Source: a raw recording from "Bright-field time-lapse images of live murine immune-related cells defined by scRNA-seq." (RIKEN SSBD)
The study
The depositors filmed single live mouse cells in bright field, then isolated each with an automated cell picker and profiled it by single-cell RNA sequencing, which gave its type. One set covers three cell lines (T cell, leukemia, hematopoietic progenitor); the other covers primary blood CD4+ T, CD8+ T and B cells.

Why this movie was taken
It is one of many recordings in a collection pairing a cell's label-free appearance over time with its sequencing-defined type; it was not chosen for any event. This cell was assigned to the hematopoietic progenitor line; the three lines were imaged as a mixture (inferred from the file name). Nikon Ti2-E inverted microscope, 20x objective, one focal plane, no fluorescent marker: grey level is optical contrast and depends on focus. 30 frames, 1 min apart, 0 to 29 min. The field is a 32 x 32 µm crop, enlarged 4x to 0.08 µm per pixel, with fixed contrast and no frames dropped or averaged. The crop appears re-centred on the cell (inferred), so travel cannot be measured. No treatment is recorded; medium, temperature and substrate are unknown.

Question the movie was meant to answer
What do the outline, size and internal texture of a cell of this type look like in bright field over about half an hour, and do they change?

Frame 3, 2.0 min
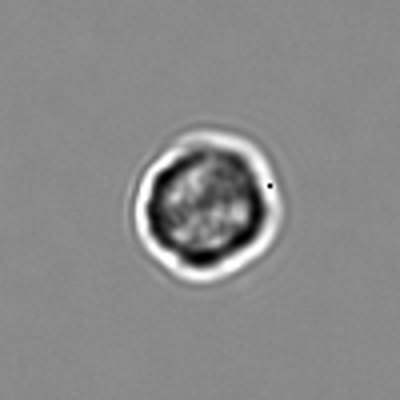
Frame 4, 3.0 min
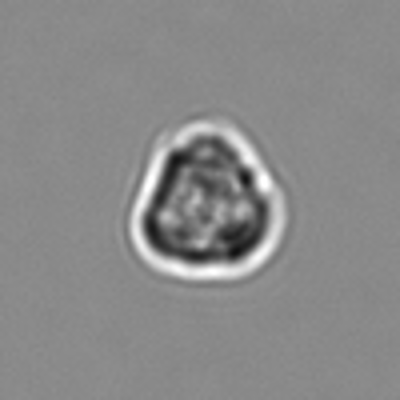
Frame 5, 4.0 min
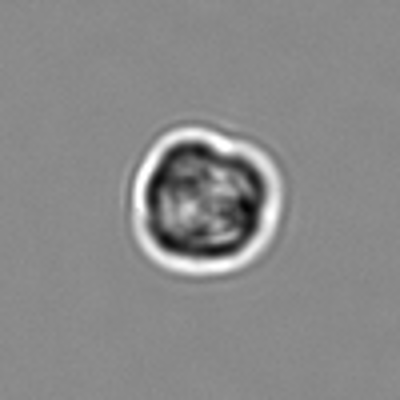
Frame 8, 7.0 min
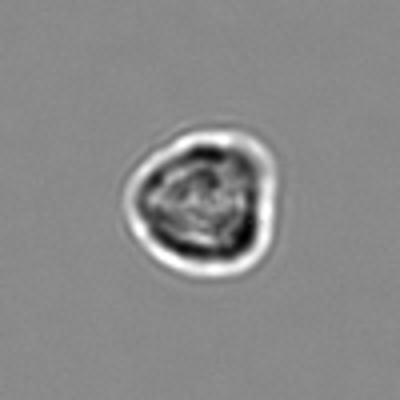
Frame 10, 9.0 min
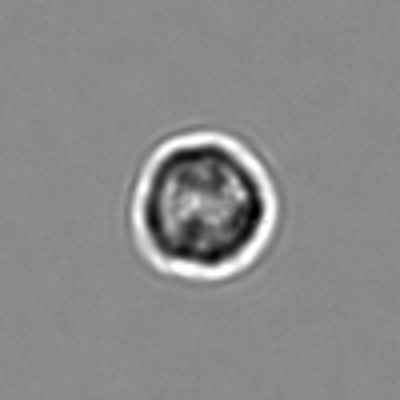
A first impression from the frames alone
Protrusions keep returning to one half of the cell, suggesting a hidden, slowly drifting polarity. Frames: read in the fixed orientation of the crop, most distinct pale or pointed protrusions fall in one half of the margin. They cluster near one end at 2-3, 8 and 10 min, then about a quarter turn away at 13, 15, 19 and 21 min, and slightly further round at 23 and 26 min. The opposite half more often keeps a thick dark margin (clear at 8, 13, 20 and 26-28 min). Exceptions are a pale corner at 18 min and dark-margined shoulders at 20-21 min. The notes concluded there was no sustained front, which is true of any single protrusion. The sites nevertheless look non-random over about 25 min. Established: blood cells can polarise, with weak or protrusive cortex at one pole and myosin-rich cortex at the other. Inference: a protrusion-prone cortical region may outlive each bulge. Oblique illumination or cell tilt could bias rim contrast, but would not by itself place the lobes. The bias was judged by eye after the fact and the cell also turns.

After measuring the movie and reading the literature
Bulges of one blood progenitor briefly remember direction
In 1 of 4 filmed mouse blood-progenitor cells, bulges clearly tended to appear near where the cell had bulged during the previous five minutes or so, but a fixed favoured side was not shown, a steady drift could not be told from aimless wandering, and the pale rim is probably mostly an optical effect.

Against the claim first: a fixed favoured half is not shown, a directed drift cannot be told from wandering, and the pale rim does not follow the bulges. Two tests could not be run: a bead or dead-cell control for the optics, and a cortical reporter for cause.

Rounded blood-lineage cells often push out short-lived bulges, and the question was whether this one kept a hidden favoured side. The bulges the reader named are real, but equally large ones appear at upper right, lower right, right and bottom, and several were not listed. The best half of the margin holds 61-70% of prominent bulges, which random placement reproduces (p 0.14-0.40). Two sister cells gave similar isolated hits. Power is limited, so a modest bias remains possible.

The average bulge direction does move from top to left to lower left (121, 172, 239°). But this rests on the first twenty minutes, and a simulated sector that wanders with no net direction passes the same tests about three times in four.

What holds up is a short memory. In 1 of 4 progenitor cells, this one, directions one to five minutes apart are more alike than shuffled frames on every contour tried (cosine 0.25-0.36, p ≤0.004), and the likeness is gone by about six to ten minutes. Two sisters show none and a third only a trace (about 0.1). Even or odd frames taken alone are not significant. At one frame a minute, a lasting bulge cannot be separated from a new one beside it, so regrowth on soft cortex is inference. Interior rotation could not be followed.

The pale rim favours the upper left, opposite the brightest halo throughout, and every progenitor cell has a halo bias of its own direction. Uneven optics is the likely main cause. A residual remains after allowing for the halo, one rim measure shows no bias, and sister cells have no significant darkest-rim bias, so this is not proved. Pale rim and lobes agree no better than at shifted times, though their drift rates are not significantly different. Re-centring and enlargement should not create a memory of direction (inference).

The record does not mention protrusion direction and no paper was found. The nearest paper opened, PMC10778383, shows one-sided blebbing in some fibrosarcoma cells; PMC5010735 reports randomly oriented blebs. What is left as new is a minutes-long memory in one cell. Faster imaging of many such cells would decide whether it is real.

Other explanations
CHANCE / SELECTION, about 20%: many measures on a post hoc claim. The memory survives a four-cell correction, but not correction for every measure tried; drift and fixed half do not survive.

LASTING HIDDEN POLARITY (the reader's idea), about 10%: predicts memory beyond 10 min and pale rim tracking lobes. Lobe memory is -0.12 to 0.11 at 10 min; lobe and pale directions agree no better than at shifted times (cosine 0.08-0.18 against 0.12-0.18). Not excluded: the difference in drift rate between lobes and pale rim is 3.0-4.5°/min with intervals spanning zero (-2.5 to 10.0). No cortical reporter.

ROTATION of a lopsided body or nucleus, about 10%: interior rotation not trackable at 1 min (peak correlation 0.38 against 0.33 for distant frames; 7 of 29 steps above the null).

OPTICS OR PROCESSING making the lobe memory, about 5%: tilt would hold lobes at one angle, whereas halo direction is near constant and lobes move. Bicubic enlargement acts within frames and re-centring moves the crop without turning it (inference); lobes of 0.4-1.8 µm are about 1-6 raw pixels, so small ones are near resolution.

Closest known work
NEAREST, PMC10778383 (opened, passages): HT1080 fibrosarcoma under Arp2/3 inhibition; some cells bleb all round, others at one edge depleted of vimentin. Same: one-sided protrusion differs between single cells. Differs: fibrosarcoma, drug-treated, fluorescent marker. Left as new: only a minutes-long directional memory in one untreated (no treatment recorded) blood progenitor.

PMC5010735 (opened, passages): zebrafish mesendoderm progenitors; blebs poorly oriented in runs (polarisation 0.187), random in tumbles. Same: protrusion directions quantified. Differs: migrating in embryo.

PMC4328143 (opened, passages): blebbing treated as random contractility fluctuations that can grow into a stable polarised bleb. Same: unpolarised blebbing progenitor in suspension. Differs: this cell never locks.

PMC4749172 (opened, passages): blebbing carcinoma cells oriented by an electric field; external cue.

PMC5532237 (not opened; abstract): Dictyostelium bleb sites predicted from concave contour; a possible mechanism, untested here.

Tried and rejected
Drift as evidence of a moving pole: rejected as undecidable, because undirected wandering passes the drift tests 72-74% of the time, although the tests do find simulated drift (power 75-83% at moderate noise). Third-moment radius from the mask centroid, R=0.61: rejected, since halo-width asymmetry shifts the centroid; re-centred lobe moment gives R=0.42, block p 0.058. Pale-plus-radius lobe score, R=0.53 at 140°: not used, it mixes in the pale bias. Claim that pale rim and lobes drift at different rates: withdrawn, intervals span zero. Interior rotation: unresolved. T cell as positive control: its elongation persists in the radius profile (0.30 at 10 min against -0.05 here) but not in the lobe test, so that test misses two-ended elongation. Drift in pale-rim direction also reached p 0.018 in p7_30, 0.026 in the T cell and 0.012 in the leukemia cell, a sign of how easily that test is met. A check returned nothing (timed out or failed) and a check stopped with an error before p7_20; a check completed both.

